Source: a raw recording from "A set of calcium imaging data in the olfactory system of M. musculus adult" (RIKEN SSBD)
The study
Two-photon GCaMP imaging in living adult mice of sensory neuron cell bodies, their axon terminals in glomeruli, and mitral/tufted cells, comparing activity during nasal airflow and during odors at several dilutions.

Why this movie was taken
It is one recording of an odor series, here hexanoic acid (1:100, inferred from the file name), in a tracheotomized mouse with artificial sniffing (one cycle per 0.6 s, inferred). GCaMP3 reports calcium in mitral/tufted cells (dendrites in glomeruli, inferred). Both panels show the same 509 x 509 µm field, 1.99 µm per pixel. Left: fluorescence in gray. Right: dF/F against the mean of 48-53 s; black no change, red to yellow to white increase, blue to cyan decrease. The 88 frames are 0.429 s apart, a 3-frame running mean, from 39.9 to 77.3 s of an 81 s recording. Stimulus times are not recorded; onset near 55 s is inferred from other trials of the series, and offset is unknown. There is no motion or bleaching correction, detector offset is not subtracted, and the scan is too slow to resolve sniffs; fast flicker or banding may be aliasing.

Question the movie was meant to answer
Does mitral/tufted cell calcium change around the time of the odor, and if so where, when and in which direction?

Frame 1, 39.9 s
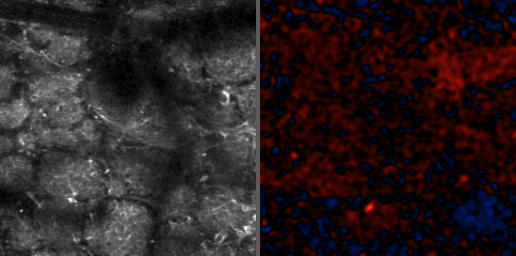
The mitral and tufted cells of the olfactory bulb, its output neurons, each send an apical dendrite into a glomerulus and branch into a tuft. There, sensory axons expressing (in general) a single receptor type release glutamate onto them, while periglomerular and other interneurons restrain both the axon terminals and the tufts. Depolarization and spiking let calcium into the dendrites, so GCaMP3 brightens; inhibition below a tonic level can dim it. The rounded, finely textured patches, several about 100 µm across, are probably glomeruli filled with these tufts, and the bright threads and spots between them are probably dendrites and small cell bodies. The dark bands and central shadow are probably blood vessels absorbing light.

Artificial sniffing presumably drives airflow through the nose already, and in other work airflow alone excites some sensory neurons mechanically. Hexanoic acid should add to, or subtract from, that ongoing drive.

No odor is expected yet. Calcium sits slightly above the later 48-53 s reference across much of the field, most clearly in a patch beside the shadow, while one glomerulus sits below it. These weak, opposite offsets suggest that resting activity differs between glomeruli and wanders, although slow drift or bleaching could explain the broad part.

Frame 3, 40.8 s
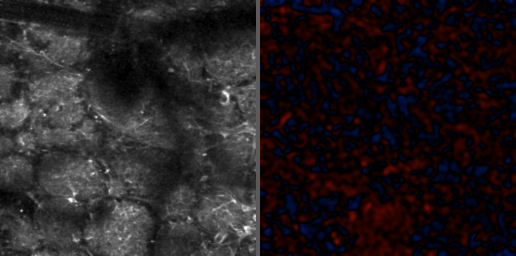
The mitral and tufted tufts are drifting back toward their reference calcium level, each glomerulus on its own course. Within about 0.9 s the raised patch beside the shadow fades into background flicker, and the glomerulus that had been below reference recovers. Tufts in the large, brightly textured glomerulus low in the field stay slightly above reference, while a small spot at its border, possibly a dendrite or juxtaglomerular cell body, loses its signal by 40.8 s.

The opposite movements probably reflect small local shifts between airflow- or spontaneously driven sensory input and periglomerular inhibition, with calcium clearing as tuft firing eases. The field-wide part of the decline need not be neural: slight tissue movement or aliased sniffing could produce it. It is too fast for bleaching, so my earlier suggestion of bleaching or slow drift now looks unlikely. With no odor expected, this shows how much the baseline can wander.

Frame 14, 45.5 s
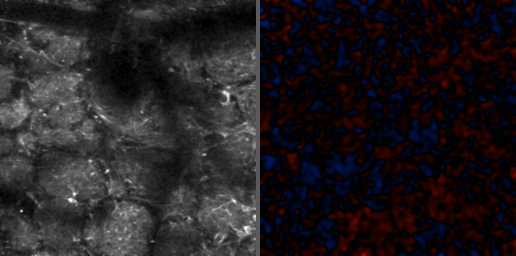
Mitral and tufted tufts are still fluctuating glomerulus by glomerulus, with no odor expected. In the large low glomerulus, calcium climbs to about 9% above reference near 42.0 s, is back near it by 42.9 s, and lifts weakly again at 43.3 and 45.0 s. The upper glomerulus near the right edge lifts separately at about 41.2, 42.9 and 44.2 s. The smaller glomerulus beside the large one is faintly raised by about 44.6 s and then fades. Meanwhile the fibrous area below the shadow dips briefly near 43.8 s, and by 45.5 s the glomerulus above and to the left of the large one is partly below reference.

The spacing of about 1.5 s is what a 0.6 s sniff would give when sampled every 0.429 s. Sensory axons entering these two glomeruli are therefore probably excited by airflow with each sniff, as about half of glomeruli are in other work (PMC13116878), and sister cells share that input. Periglomerular inhibition could produce the dips. These weak, staggered shifts do not resemble a common stimulus response.

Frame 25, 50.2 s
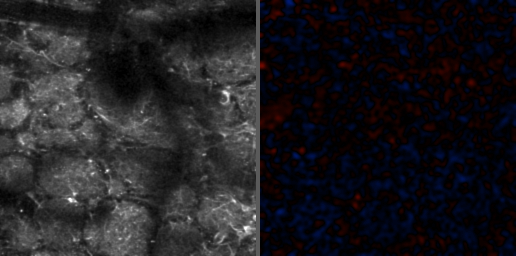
Resting mitral and tufted tufts keep shifting separately, still before the expected odor. The clearest case is the small bright glomerulus at the left edge: its calcium falls below reference by 47.2 s, stays low through 48.5 s, then sits slightly above it at 49.4 and 50.2 s. A dip confined to one glomerulus probably reflects a brief loss of shared sensory drive or extra periglomerular inhibition, with a modest rebound.

The glomerulus above and to the left of the large one recovers from its dip by 46.3 s and is faintly raised around 48.5-49.4 s. A small patch at its border, perhaps a juxtaglomerular cell or small tuft, brightens separately at 47.6-48.5 s, then fades.

The rise at 46.3 s spans several glomeruli and the tissue between them, so aliased sniffing or movement is as likely as shared drive. After 48 s the frames belong to the reference itself, so the quieter map does not show that activity fell.

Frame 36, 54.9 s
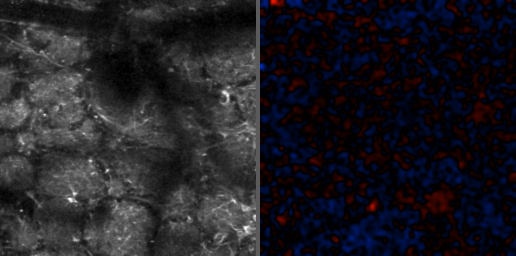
At about the inferred odor onset, the mitral and tufted tufts still show mostly resting fluctuation, with one possible early response. At 54.9 s calcium rises by about 7% across the smaller glomerulus beside the large low one, while the large one sits slightly below reference. Such a patch would fit sensory axons beginning to drive one glomerulus, with periglomerular or short-axon cell inhibition perhaps restraining its neighbor. However, the large glomerulus also dipped at 51.9 s, and the rise is no stronger than earlier spontaneous ones, so only its persistence would tie it to hexanoic acid.

The small bright glomerulus at the left edge dips again at 52.8-53.2 s, by about 8%, then partly recovers by 54.9 s. Its repeated loss of calcium suggests that its tufts have tonic drive that intermittently fails or is inhibited, though aliased sniffing could contribute.

A small spot at the large glomerulus's upper border, possibly a juxtaglomerular cell or dendrite, brightens by 53.7 s and persists at 54.9 s.

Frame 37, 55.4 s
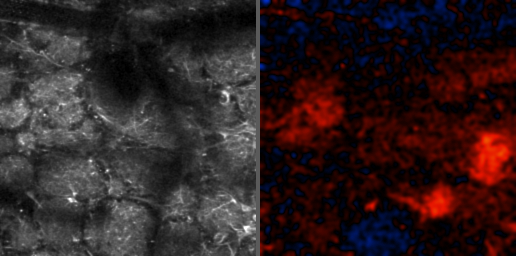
Several groups of mitral and tufted tufts are now driven together, the first change that looks like a response to hexanoic acid. Within one frame, calcium rises strongly across a dim glomerulus near the right edge and across the smaller glomerulus beside the large low one, and more weakly in a glomerulus left of the shadow. Sensory axons whose receptors bind the acid probably release glutamate there, and sister cells fire together. The small glomerulus's rise at 54.9 s now looks like the start of this response, though the running mean blurs exact onset. A strand leading from it along the large glomerulus's upper border also brightens, probably a dendrite of an activated cell.

The large glomerulus instead falls further below reference across most of its tufts. Lateral inhibition through periglomerular or short-axon cells, or loss of airflow-driven input, could explain this. The weak rise between glomeruli may be out-of-focus dendrites, scattered light or movement.

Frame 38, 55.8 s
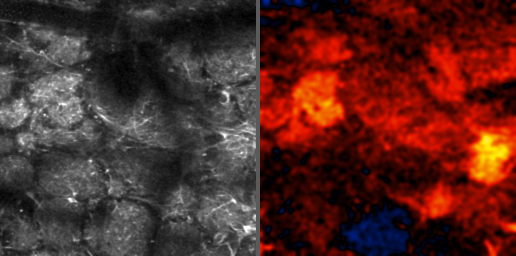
The mitral/tufted response is strengthening and recruiting more glomeruli, on different time courses. Tufts in the glomerulus near the right edge climb further to the strongest signal in the field. Left of the shadow, the rise, earlier strongest in the lower part, now fills the whole bright patch, which may be two adjoining glomeruli. The glomerulus above it, the elongated one right of the shadow, the small left-edge one and the fibrous area beside and below the shadow join more weakly, each at roughly 20-30% above reference. Sensory axons with different sensitivity to hexanoic acid probably recruit these tufts at different speeds, while calcium accumulates with continued firing.

The smaller glomerulus beside the large low one still gains calcium, from about 30 to 40% above reference, but more slowly than the right-edge one, which more than doubles. It started earliest, so feedback inhibition may already be limiting it.

The large glomerulus stays below reference, now with a sharp border, while tufts to its left rise only slightly. That selectivity argues against a field-wide brightness artifact, although out-of-focus dendrites or scattered light probably contribute to the diffuse rise above.

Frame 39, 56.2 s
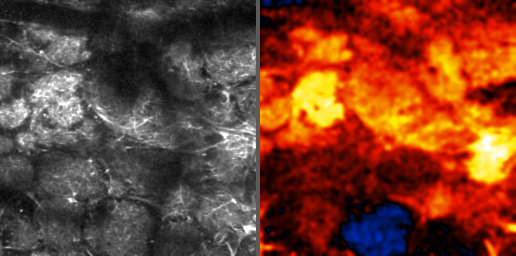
The mitral/tufted response is spreading and strengthening abruptly, with many glomeruli now active together. In one frame, calcium rises steeply in tufts left of the shadow, in the glomerulus above them and in an elongated one right of the shadow; the right-edge glomerulus stays strongest. The upper glomerulus near the right edge reaches about 50% above reference, and the small left-edge glomerulus, which dipped at rest, climbs to about 70%. A second odor-laden sniff may have delivered more acid, recruiting less sensitive axons and adding calcium before the first rise cleared. The running mean blurs the timing.

The fibrous area below the shadow now responds strongly, with streaks along its fibres and a sharp lower edge. This favors calcium in mitral/tufted dendrites over scattered light, though out-of-focus tufts probably contribute. Its rounded outline suggests a glomerulus lying partly under the vessel shadow.

The large low glomerulus falls further, to about 10% below reference, while the small one beside it makes a last, smaller gain to nearly 50%. Inhibition recruited by the active neighbors, or lost airflow-driven input, could hold the large one down.

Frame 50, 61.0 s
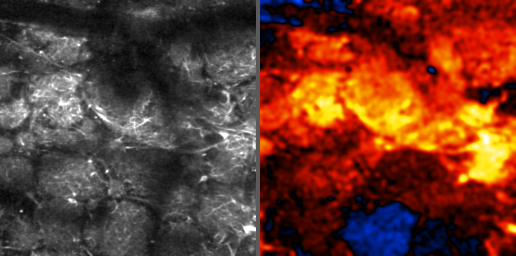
The mitral/tufted response peaks between 56.7 and 57.1 s and then splits into transient and sustained parts. Calcium falls quickly by 58.0 s in several groups, then more slowly. The small left-edge glomerulus, the elongated one right of the shadow and the patch left of it lose much of their rise, although that patch's lower part holds on; the upper glomerulus near the right edge falls by nearly half. The right-edge glomerulus and fibrous area below the shadow remain strongly active at 61.0 s. Receptor adaptation, presynaptic inhibition of axon terminals and recurrent inhibition probably trim the response unequally; whether odor continues is unknown.

The smaller glomerulus beside the large low one falls until, by about 58 s, it no longer stands out from the tissue around it, but a shared rise of 15-20% remains. The large one stays suppressed, slightly more deeply at 61.0 s, favoring sustained inhibition or lost airflow drive.

A compact, teardrop-shaped spot below the right-edge glomerulus brightens steadily from about 58 s, doubling its signal by 61.0 s as nearby tufts fade. It is probably a juxtaglomerular or tufted cell body, about 15 by 9 µm.

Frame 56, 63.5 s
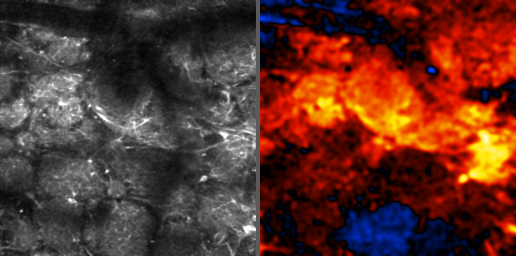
The mitral and tufted cells have settled into a slowly declining plateau, with no new group recruited. Calcium eases in the patch left of the shadow, the fibrous area and the bridge toward the right-edge glomerulus, whose tufts stay strongest. Small upturns at about 61.4 and 62.7 s ride on the decline in several glomeruli. Their spacing is close to the 1.5 s beat expected when a 0.6 s sniff is sampled at this frame rate, so the tufts are probably still being driven sniff by sniff. GCaMP3 usually loses its signal within about a second once firing stops, so both the beat and the multi-second plateau imply continuing input, from odor still present or lingering in the nose. Adaptation and presynaptic inhibition probably cause the gradual loss.

The cell body below the right-edge glomerulus stops brightening and holds at about twice its resting fluorescence.

The large low glomerulus stays suppressed with little change, and the weaker suppression to its right becomes more continuous by 63.1-63.5 s. Sustained inhibition or lost airflow drive remains plausible. The glomerulus above and to its left drifts toward reference, so its weak rise is ending.

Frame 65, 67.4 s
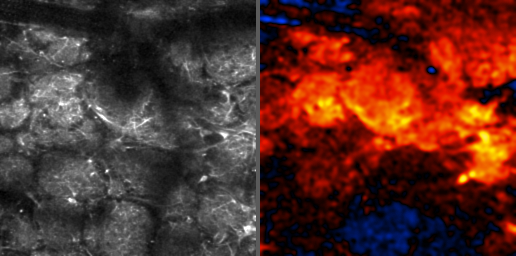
The mitral and tufted cells hold their plateau until about 66 s, then begin to lose both excitation and suppression. Until then the fibrous area below the shadow and its bridge toward the right-edge glomerulus keep lifting slightly about every 1.5 s, at 64.4 and 65.7 s, as sniff-by-sniff input sampled at this frame rate would. The weak suppression beside the large low glomerulus fades at about 66 s.

By 67.4 s calcium has fallen most clearly in the right-edge glomerulus, while the smaller patch just above it holds. The large low glomerulus moves partly back toward reference and its border blurs, even as the tissue around it dips slightly. Opposite movements toward baseline are hard to explain by a uniform brightness change. They would fit weakening sensory drive, with lateral inhibition relaxing alongside it, perhaps as odor leaves; adaptation remains possible, and one late frame cannot establish offset.

The cell body below the right-edge glomerulus dims a little near 66 s, then holds while those tufts fade. Because it did not follow them, its calcium is probably set by its own firing or input, although slow somatic clearance could also hold it up.

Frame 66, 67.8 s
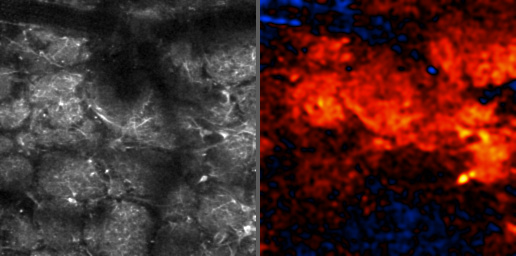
The mitral and tufted cells are now losing their response together. In one frame, calcium drops clearly in both parts of the patch left of the shadow and in the fibrous area, including the streak along its lower edge. The patch above the right-edge glomerulus, which held at 67.4 s, falls too, and the small left-edge glomerulus loses most of its remaining rise. Sensory drive is probably being withdrawn, with GCaMP3 signal decaying as firing eases. This is faster than the plateau's slow adaptation, so odor offset or clearance from the nose now seems likelier, though its time is unrecorded.

The large low glomerulus continues toward reference, its suppression now weak and broken up. Its recovery during its neighbors' decline fits lateral inhibition relaxing or airflow-driven input returning, and argues against uniform dimming.

Not all groups follow: tufts in the upper glomerulus near the right edge hold, perhaps through slower loss of input or release from inhibition. The cell body below the right-edge glomerulus gains calcium as the tissue around it dims. Slow clearance cannot raise calcium, so this cell is probably receiving fresh drive or release from inhibition.

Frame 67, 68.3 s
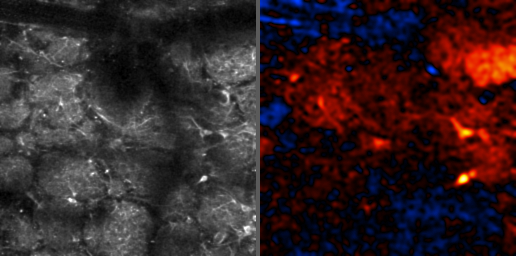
The mitral and tufted cells lose most of their shared excitation, while a few elements become more active. Calcium collapses through the fibrous area, the patch left of the shadow and the right-edge glomerulus, strengthening the case for withdrawn sensory drive and GCaMP3 decay over gradual adaptation.

As this haze clears, the cell body below the right-edge glomerulus brightens further, and a second one above it, with a tapering process, rises by about a tenth. Since both gain calcium while their surroundings lose it, they probably fire at the end of the odor, like the juxtaglomerular neurons with OFF responses in other work (PMC3578271). A spot below the fibrous area fades only slowly, as a soma or thick dendrite clearing calcium would.

The upper glomerulus near the right edge rises across most of its tuft, so its earlier hold now looks like the start of a late response. Release from lateral inhibition, rebound firing or an odor-off input could drive it.

The small left-edge glomerulus falls below reference, perhaps undershooting its tonic drive. The large low glomerulus is nearly back to reference, while the smaller one beside it, excited early, slips slightly below.

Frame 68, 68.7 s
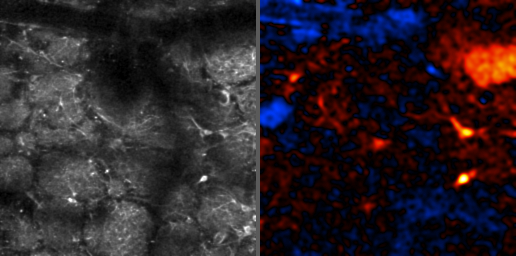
The mitral and tufted tufts have now lost nearly all their shared excitation, leaving calcium mainly in one late-responding glomerulus and a few compact elements. The right-edge glomerulus falls close to reference, and parts of the fibrous area dip slightly below it. A forked process left of the shadow stays slightly raised as the surrounding tuft fades, which slow dendritic clearance could explain. The two cell bodies near the right edge instead gain calcium again, including the one with the tapering process, so they are probably being driven.

The small left-edge glomerulus drops further, to nearly 20% below reference across its whole area. Two other small, formerly excited patches beside and beyond the large vessel fall by a similar amount. A bounded loss of this kind fits an undershoot of tonic drive, through lingering inhibition or adapted sensory axons that respond less to airflow.

The upper glomerulus near the right edge keeps gaining calcium, to about 46% above reference, as its neighbors shut down. The smaller glomerulus beside the large low one stays slightly below reference, so the group that responded first now also undershoots, while the large one has recovered.

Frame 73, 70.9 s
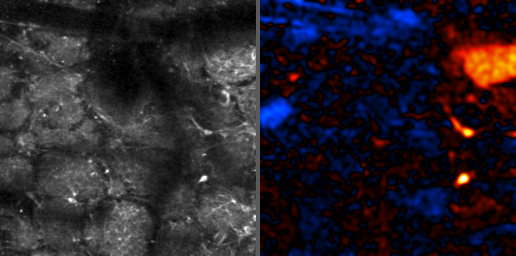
The mitral and tufted tufts of the upper glomerulus near the right edge are still gaining calcium as the rest of the field settles. Their signal climbs to about 60% above reference near 70.0 s, then eases slightly. A peak more than a second after the neighbours collapsed cannot be slow GCaMP3 decay. It implies fresh drive, probably release from lateral inhibition or odor-off sensory input, which some mitral/tufted cells signal in other work (PMC6397952).

The forked process left of the shadow fades by about 70 s and the spot below the fibrous area more gradually, as slow clearance predicts. The two cell bodies near the right edge do the opposite: the lower one climbs to about 140% above reference, and the one with the tapering process holds near 90%. Both are brighter than they were during the plateau, so they are probably firing more now.

The small left-edge glomerulus settles at its lowest level, over 20% below reference, consistent with lasting inhibition or adapted airflow input. The smaller glomerulus beside the large low one sinks to about 9% below reference, while tufts farther right rise weakly from 70.4 s, so any inhibition is not shared evenly.

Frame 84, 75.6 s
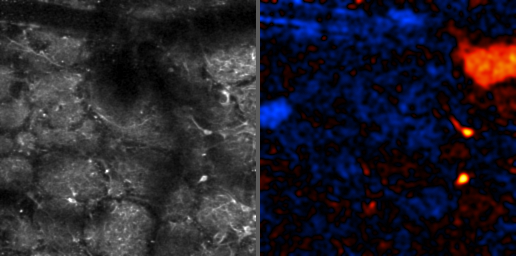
The mitral and tufted tufts of the upper glomerulus near the right edge are gradually losing their late drive. Their calcium eases in steps and by 75.6 s is clearly lower but still about 40% above reference. On the way it lifts at about 71.5, 73.0 and 74.3 s, close to the 1.5 s beat expected of a sampled 0.6 s sniff, and far more strongly than other glomeruli. These cells are therefore probably driven by airflow with each sniff, at a falling rate, rather than by self-sustained rebound alone; release from inhibition could still be what strengthens that drive.

The small left-edge glomerulus remains about 20% below reference. Its loss now outlasts its brief resting dips, favoring prolonged inhibition or adapted airflow-driven input over chance fluctuation.

The two cell bodies near the right edge part ways. The lower one loses about a quarter of its signal from 71 s, while the one with the tapering process stays near its peak until about 74.5 s and then drops. Separate time courses favor continued firing of each cell over a focus shift. The weak dip spreading across the central field also extends over the vessel region, so movement or focus drift may contribute alongside reduced tonic activity.

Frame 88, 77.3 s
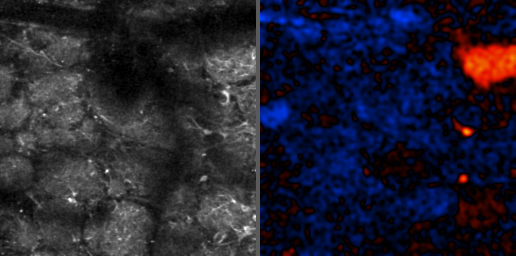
The mitral and tufted cells are losing much of their remaining odor aftereffect. The two cell bodies near the right edge now lose calcium much faster than before. The lower one falls from about 100 to under 40% above reference in less than 2 s and shrinks and dims clearly even in raw fluorescence by 77.3 s. The other drops to about half its peak by 76.4 s and then levels off, its tapering process fading. This faster fall fits cells that had kept firing and are now stopping or slowing, and rules against passive somatic clearance as the explanation for their long activity. Because both fall at nearly the same time, a small focus shift remains possible, though the second cell's levelling off speaks against it.

The upper glomerulus near the right edge continues its slow decline but stays well above reference, so its late drive is waning, not finished. The small left-edge glomerulus recovers only slightly, so inhibition or weakened airflow-driven input has largely persisted.

The glomerulus above and left of the large one joins the weak, broad dip. Because that dip spans several glomeruli and the tissue between them, movement or focus drift is as likely as lower tonic activity.

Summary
Each glomerulus gathers axons of one sensory neuron type onto mitral/tufted tufts, while periglomerular and short-axon interneurons shape the output. From 39.9 to 54.5 s, with no odor expected, tuft calcium wandered weakly. Some glomeruli, including the large low one and the upper one near the right edge, fluctuated at the 1.5 s beat expected of sampled sniffs, so airflow probably drives them at rest. The small glomerulus beside the large low one rose faintly at 54.9 s. At 55.4 s several groups rose together and the large low glomerulus fell further below reference. More joined by 56.2 s, and calcium peaked at 56.7-57.1 s. The small glomerulus soon stood out no more, but the right-edge glomerulus, the patch left of the shadow and the fibrous area held a slowly declining plateau with the same beat. Between 67.4 and 68.7 s this excitation collapsed as the large glomerulus recovered, probably because sensory drive was withdrawn. The upper glomerulus near the right edge and two cell bodies then rose, peaking around 70 s or later. The small left-edge glomerulus fell about 20% below reference.

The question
Yes: mitral/tufted calcium changes around the inferred onset, in both directions. It rises in many glomeruli from about 55 s (55.4-57.1 s) and stays high in some until about 67 s. It falls by about 10% in the large low glomerulus until about 68 s. Later, the upper right glomerulus rises again and the small left-edge one drops (68.3-77.3 s). Two repeat trials of the same field show these changes at nearly the same times, so they are tied to the stimulus rather than chance; in one repeat, the fibrous area stays excited after the collapse. The movie answers where and in which direction clearly, but when only partly: stimulus times are unrecorded, the running mean blurs onset, and sniffs appear only as a slow beat. Without an airflow-only trial for comparison, the acid cannot be separated from other effects of switching the odor line, nor inhibition from lost airflow drive. Tissue shifts sideways by only about 1 µm, but a change in depth could contribute to the late, broad weak dip.

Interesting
1. The upper right glomerulus reaches about 60% early, sags to about 35% during the plateau, then climbs back to about 60% as its neighbors collapse. Its sniff-like beat is present at rest and strongest late. This suggests airflow-driven input released from inhibition, or an odor-off input; self-sustained rebound seems less likely. I am confident of the late rise, not its cause. Imaging the axon terminals while varying odor duration, with GABA receptors blocked locally, would separate these.

2. The large low glomerulus also beats with the sniffs at rest, loses most of that beat while suppressed, and partly regains it afterwards. This fits lost airflow drive, and in other work suppressed mitral/tufted signals nearly always came with suppressed glutamate input (PMC8059884), but inhibition could damp the beat too. The small left-edge glomerulus is excited, then stays below reference for about 9 s and loses its beat. I am fairly confident of the patterns. Recording with and without airflow, then silencing short-axon cells, would test this.

3. Two cell bodies near the right edge gain calcium as the surrounding tufts collapse, stay high for about 5-7 s, then fall. They brighten at the same moment in both repeats. They resemble juxtaglomerular cells with OFF responses (PMC3578271) and may be tufted cells; I am fairly confident of the rise, but not of cell type. Volume imaging with a static red marker, or targeted recording, would test this.

